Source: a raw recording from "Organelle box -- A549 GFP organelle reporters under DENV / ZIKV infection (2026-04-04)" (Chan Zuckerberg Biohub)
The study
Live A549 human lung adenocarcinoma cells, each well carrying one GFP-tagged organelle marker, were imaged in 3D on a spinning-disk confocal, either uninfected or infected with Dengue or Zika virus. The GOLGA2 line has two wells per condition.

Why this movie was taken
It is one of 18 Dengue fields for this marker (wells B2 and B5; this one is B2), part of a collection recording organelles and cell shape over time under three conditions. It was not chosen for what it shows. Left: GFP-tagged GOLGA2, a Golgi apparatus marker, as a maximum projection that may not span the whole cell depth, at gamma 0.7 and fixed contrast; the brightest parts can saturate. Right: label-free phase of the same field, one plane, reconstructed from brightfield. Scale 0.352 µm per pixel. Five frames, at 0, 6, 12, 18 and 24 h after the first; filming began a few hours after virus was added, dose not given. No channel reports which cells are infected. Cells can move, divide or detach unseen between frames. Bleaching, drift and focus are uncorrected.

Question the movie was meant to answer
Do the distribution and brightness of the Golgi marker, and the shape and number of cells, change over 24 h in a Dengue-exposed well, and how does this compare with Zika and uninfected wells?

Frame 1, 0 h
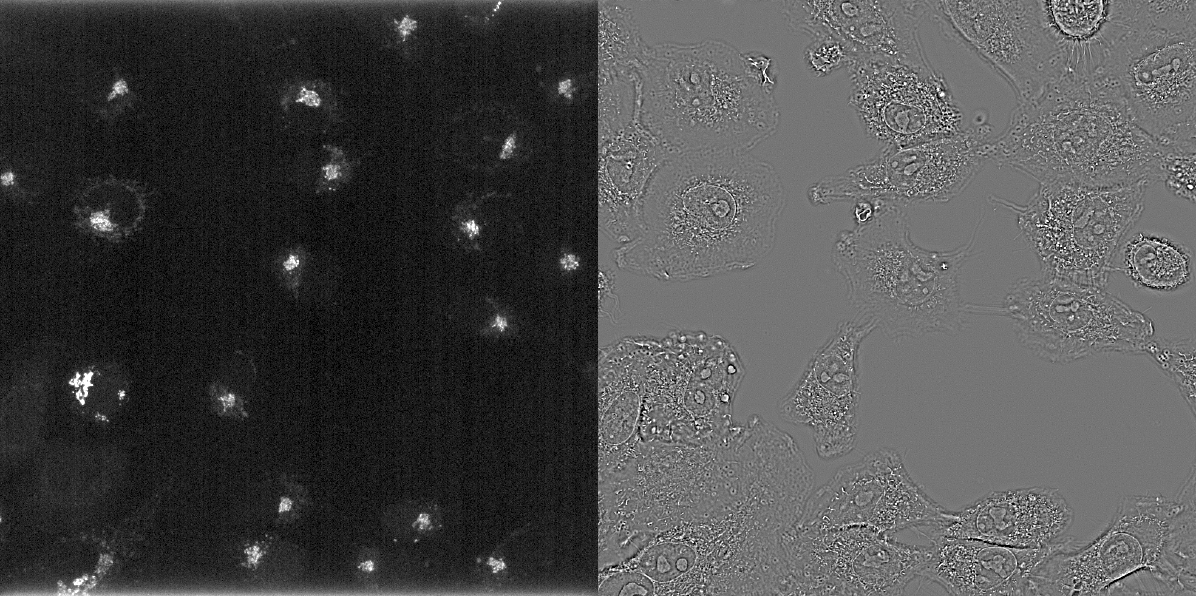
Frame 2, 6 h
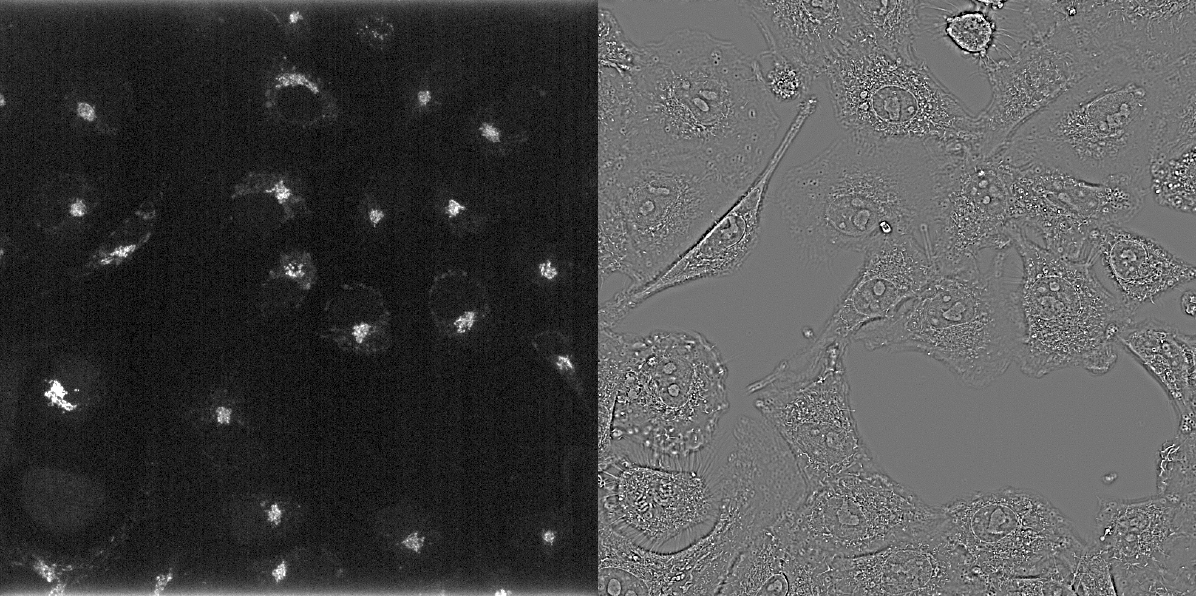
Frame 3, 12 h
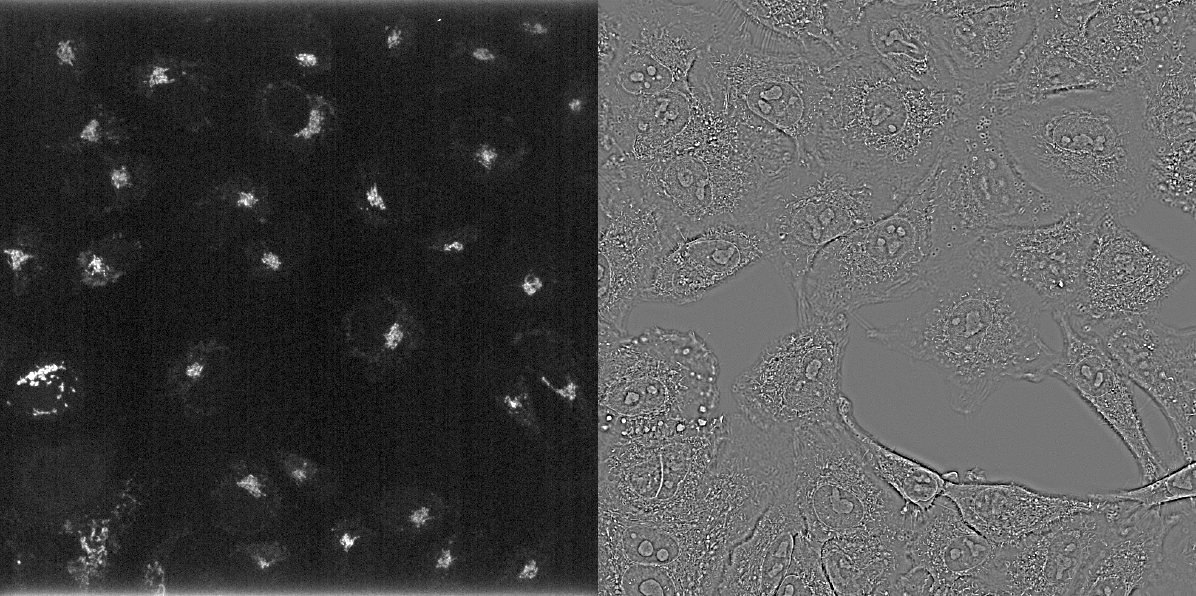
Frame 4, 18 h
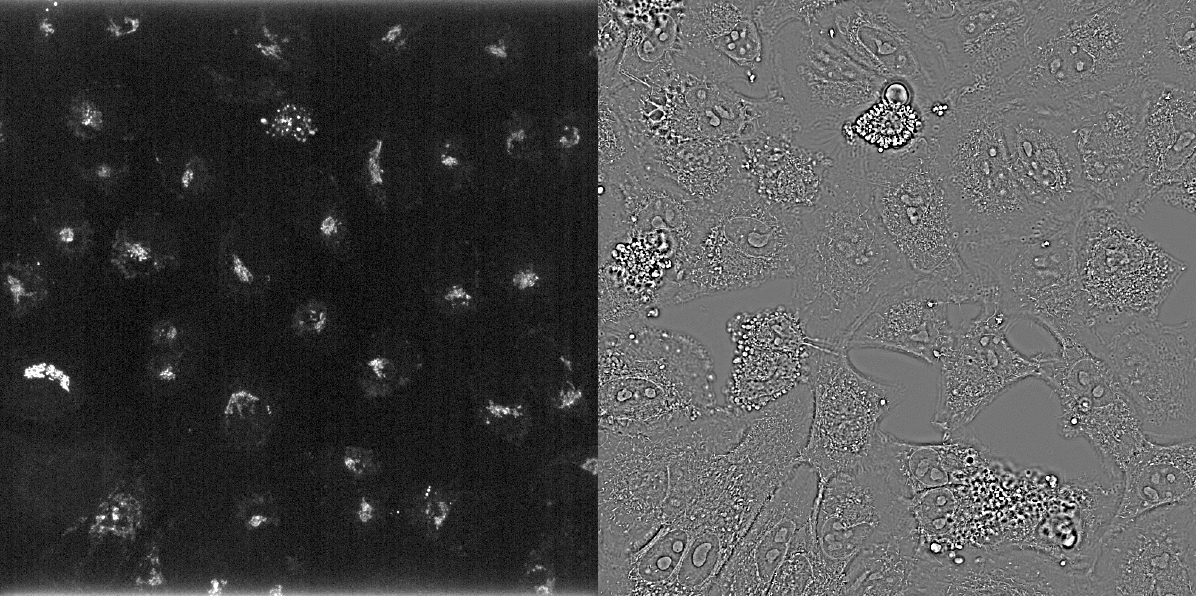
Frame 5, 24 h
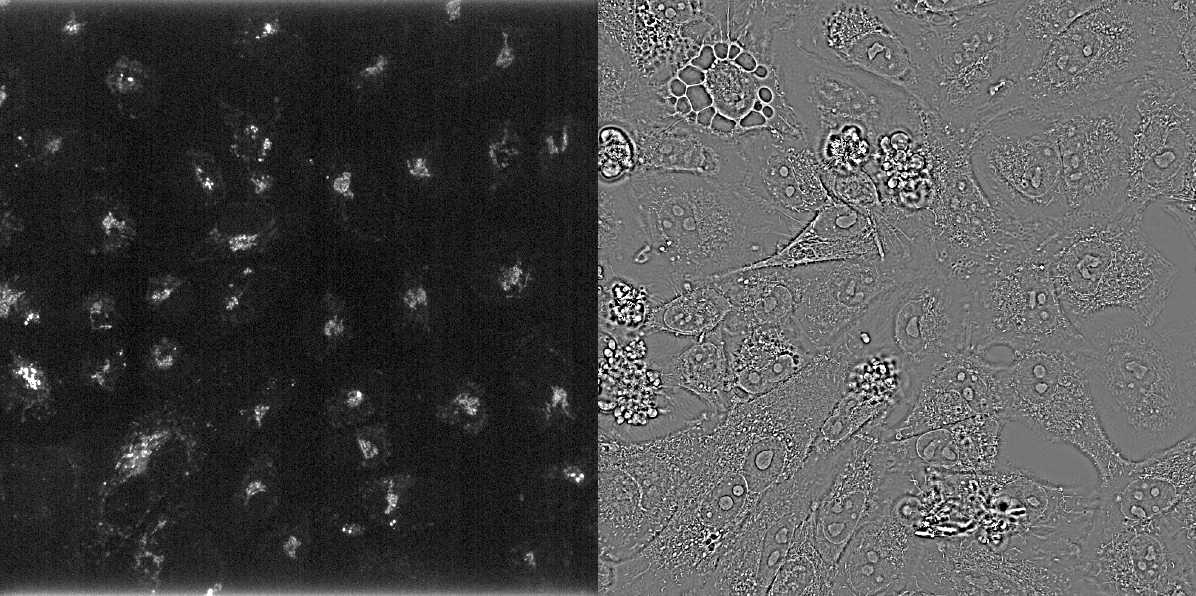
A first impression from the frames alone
Some cells that turn granular may recover instead of dying. Seen: at 18 h a densely granular, contracted cell or pair left of the gap holds two small gathered Golgi bodies. At 24 h a spread, still mottled cell with a gathered Golgi lies at almost the same field position, and no blebbed mass lies exactly there. A flat granular cell at right at 18 h also has a much less granular successor at its position, with a gathered though wider Golgi. In contrast, the cell near the top had a punctate Golgi at 18 h and blebbed clusters followed. Inference: granularity may be a reversible stress state, and Golgi scattering, not granularity, may mark commitment to death. A rounded granular cell somewhat further right at 24 h could instead be the displaced original, so identity is uncertain.

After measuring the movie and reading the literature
Granular cells: survival plausible, recovery not shown
One mildly grainy cell in a Dengue-exposed well was still spread and intact-looking 6 hours later, but the strikingly granular object beside the gap looks like two cells whose later identity is unknown, so recovery from a dying state is not shown.

Decisive tests could not be run: no continuous tracking, caspase, membrane-integrity or infection signal exists here. Of the two granular objects named, one can be followed and none is shown to recover from a dying state.

The flat cell at right persists. Its outline and nucleus match, and its next Golgi is 13 px away with the following one at 111 px. Its texture changes mildly (SD 35.8, 42.0, 35.0 at 12, 18, 24 h). Texture over the whole cell area rose meanwhile (29.9, 31.3, 33.5), so field-wide defocus is not the cause; local thickness or plane may be. It never blebbed, and its Golgi widened.

The left object appears to be two cells: an internal boundary and a small Golgi on each side. Daughters re-spreading into the mother's footprint are known, but this margin is more beaded than in uninfected pairs viewed, the two Golgi signals are unequal, and no division was seen. At 24 h a mottled spread cell lies there. Its Golgi is 6 px from the pair's midpoint, closer than chance, but 15 and 26 px from the actual bodies, where chance is roughly 10-24%. Texture hardly changes (55.6 to 52.7). A displaced original or a replacement remains possible.

Across six movies, granular positions not yet blebbed lost texture by the next frame in 69 of 79 infected and 13 of 13 uninfected cases. This is expected when maxima are selected and cells move; allowing 40 px of movement gives 50 of 79 and 11 of 13. Zika at 18-24 h went against the trend, 3 of 8. These are positions, not tracked cells.

The Golgi rule is not established. The top cell was already blebbed when its Golgi was punctate. Among 53 infected positions with a nearby Golgi, blebbed texture came nearby in 1 of 8 with scattered and 3 of 45 with gathered Golgi. Median Rg was larger before blebbing (3.20 against 2.34 µm), in the proposed direction, but with four events and p=0.14. Individual gathered-Golgi positions that became blebbed are cautions, as projection can assign a Golgi to a mass lying above it.

The nearest opened work is anastasis; flavivirus dispersal of GM130 is also known. No paper accompanies the record. Projection, one phase plane and 6 h gaps could produce the apparent recovery. Best reading: ordinary survival of one cell, and a probable pair with unknown fate.

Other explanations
A. Reversible stress or infection-related granularity: about 20%. For: the right cell's fall is not field-wide focus; a spread cell sits at the left position. Against: left texture nearly unchanged; the fall also occurs uninfected; no reporter.
B. The left object died or detached and a neighbour filled the space: about 30% for that object (an alternative to its survival, overlapping the pair reading). For: the field crowds and a granular mass lies to the right. Against: that mass overlies a spread cell whose Golgi lies at its lower edge, so no link to the pair is visible.
C. Golgi scattering marks commitment to death: about 10%. Test run: of 53 infected granular, not yet blebbed positions with a nearby Golgi, 4 had a blebbed texture within 40 px at the next frame. Median Golgi Rg was 3.20 µm in those 4 against 2.34 in the other 49 (p=0.14): the direction favours the rule, but n is too small. Scattered Golgi (Rg at least 4) preceded blebbing in 1 of 8; gathered Golgi in 3 of 45. By eye, one of the 4, main (63,114), is next to a vacuolated cell and may not be death. Already blebbed objects often had a compact nearest Golgi, though it may belong to a neighbour.
Single cautions, not disproofs: Zika (166,116), gathered then blebbed at that place; the brightest-Golgi cell, one gathered arc when flat at 18 h, under a blebbed mass at 24 h that may be another cell lying on top.
D. Local focus or plane difference: still possible for the right cell; it does not explain the left beading.

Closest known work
Nearest opened: PMC5655817 (passages), anastasis: cells recover after shrinkage, blebbing and caspase activation when a toxin is removed. Same: apparent return from a death-like shape. Differs: caspase-defined, stimulus removed, no virus. Left as new: nothing demonstrated; only an untested suggestion of reversal in a flavivirus-exposed well.
PMC8648732 (passages): DENV and ZIKV disperse GM130 (GOLGA2), fixed at 48 h post infection. Same marker and viruses; no single-cell fate.
PMC7614879 (passages): daughters re-spread along retraction fibres into the mother's footprint; MCF10A, uninfected.
Not opened, search openings only: PMC6992570 (HSV-1, GM130 Golgi stress, apoptosis), PMC8215223 (mitotic Golgi fragmentation), PMC11166935 (label-free SARS-CoV-2 organelle dynamics to death).

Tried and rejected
Whole-field registration: zero GFP shifts from 6 h onward probably lock onto fixed camera pattern and phase shifts were incoherent; not used. Golgi signal matching: pair sum 87 against 64 for the mottled cell, inconclusive. Texture survey: positions mix edges, dividing cells, debris and possibly repeat cells, so the counts and p value are descriptive. Earlier idea that field focus explains the right cell: went against me. Two Zika and two uninfected movies were not opened.
Could processing produce it? The GFP maximum projection can merge or hide Golgi from overlapping cells and can misassign a Golgi to a mass above it; the single phase plane can change texture with height; 6 h sampling permits identity swaps; saturation compresses bright Golgi. These could produce the apparent recovery and the apparent Golgi rule.

